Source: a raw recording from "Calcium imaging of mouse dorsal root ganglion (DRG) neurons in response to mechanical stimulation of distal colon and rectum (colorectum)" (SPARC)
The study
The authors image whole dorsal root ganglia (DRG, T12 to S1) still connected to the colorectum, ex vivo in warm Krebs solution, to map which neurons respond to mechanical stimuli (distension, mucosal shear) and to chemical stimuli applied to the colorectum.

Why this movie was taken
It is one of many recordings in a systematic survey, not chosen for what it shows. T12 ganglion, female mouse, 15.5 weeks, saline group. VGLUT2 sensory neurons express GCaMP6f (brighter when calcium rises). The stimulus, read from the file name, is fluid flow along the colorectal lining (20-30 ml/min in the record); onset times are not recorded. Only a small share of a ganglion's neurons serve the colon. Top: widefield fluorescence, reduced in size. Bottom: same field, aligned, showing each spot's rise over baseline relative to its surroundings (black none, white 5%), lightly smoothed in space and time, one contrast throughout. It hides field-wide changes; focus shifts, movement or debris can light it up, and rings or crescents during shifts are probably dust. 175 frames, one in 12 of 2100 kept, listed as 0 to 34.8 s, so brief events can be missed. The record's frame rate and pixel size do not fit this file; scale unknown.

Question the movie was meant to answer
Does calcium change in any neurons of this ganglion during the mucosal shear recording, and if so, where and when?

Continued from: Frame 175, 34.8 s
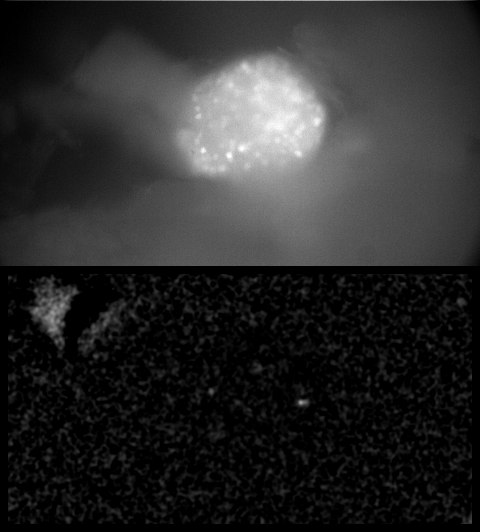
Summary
Sensory neurons in this T12 ganglion carry signals from the periphery toward the spinal cord. Spikes that reach a soma open calcium channels, GCaMP6f brightens, and pumps and buffers then restore baseline. Most VGLUT2 neurons showed no local rise. A lower-right neuron, raised at the start, emptied by about 3 s, rose again from 4.6 s, peaked at 11.4 s and was near baseline by 18.6 s. A left-sided cell rose in two steps at 17.4-19.6 s and fell by 21.6 s. Two of its neighbours rose together from about 22.4 s; the upper, the strongest of all, burst again at 27.2 and 29.2 s, while the lower, which had flickered earlier, held to about 32 s and was half recovered at 34.8 s. A second lower-right cell, one soma width from the first, rose from 27.6 s to the end. The crescents outside came from tissue beside the ganglion; the ganglion itself hardly moved, so movement does not explain these signals.

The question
Partly answered. Calcium changed in five neurons: the first lower-right soma (4.6-18.6 s; clear at 11.2 s), the left cell near 20 s, the left-hand pair (22.4 s onward) and the adjacent lower-right soma (27.6-34.8 s). A one-second flash at 15.8 s and faint early or late signals in other somata are probable; diffuse patches are doubtful. Whether shear caused any of this is not answered: onset is unknown and timings are staggered. In a repeat shear recording of the same focal plane these five stayed quiet, whereas the left-hand pair was active in one labelled distension. That weakens, but does not exclude, a shear response. Brief or ganglion-wide responses could have been missed.

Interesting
1. Neighbouring left-sided neurons became active within seconds, two nearly together. Shared input could explain this; fixed coupling is less likely, since each also fired alone and dye coupling was absent in three-month-old mice (PMC9916822). Confidence is low, with so few cells. Repeat trials with and without gap-junction block would test it.

2. Somatic calcium stayed high for many seconds in two cells. Mucosal afferents usually answer light stroking with a brief burst and are silent at rest (PMC6288476), so these plateaus suggest prolonged drive, another afferent class or spontaneous firing. GCaMP6f in these somata separates spikes at up to 4 Hz (PMC6513768), but long spike trains can also slow recovery. I am fairly sure of the durations, given the labelled times, but not the cause. Recording spikes with calcium would separate them.

3. Adjacent lower-right neurons were active in turn, with a weak third beside them after 32.8 s. The third lies where the strongest cell of the distension recording sits. Confidence is high that the first two are separate and moderate for the third. They may serve the same tissue; tracing from the colorectum would show whether any supplies the gut.

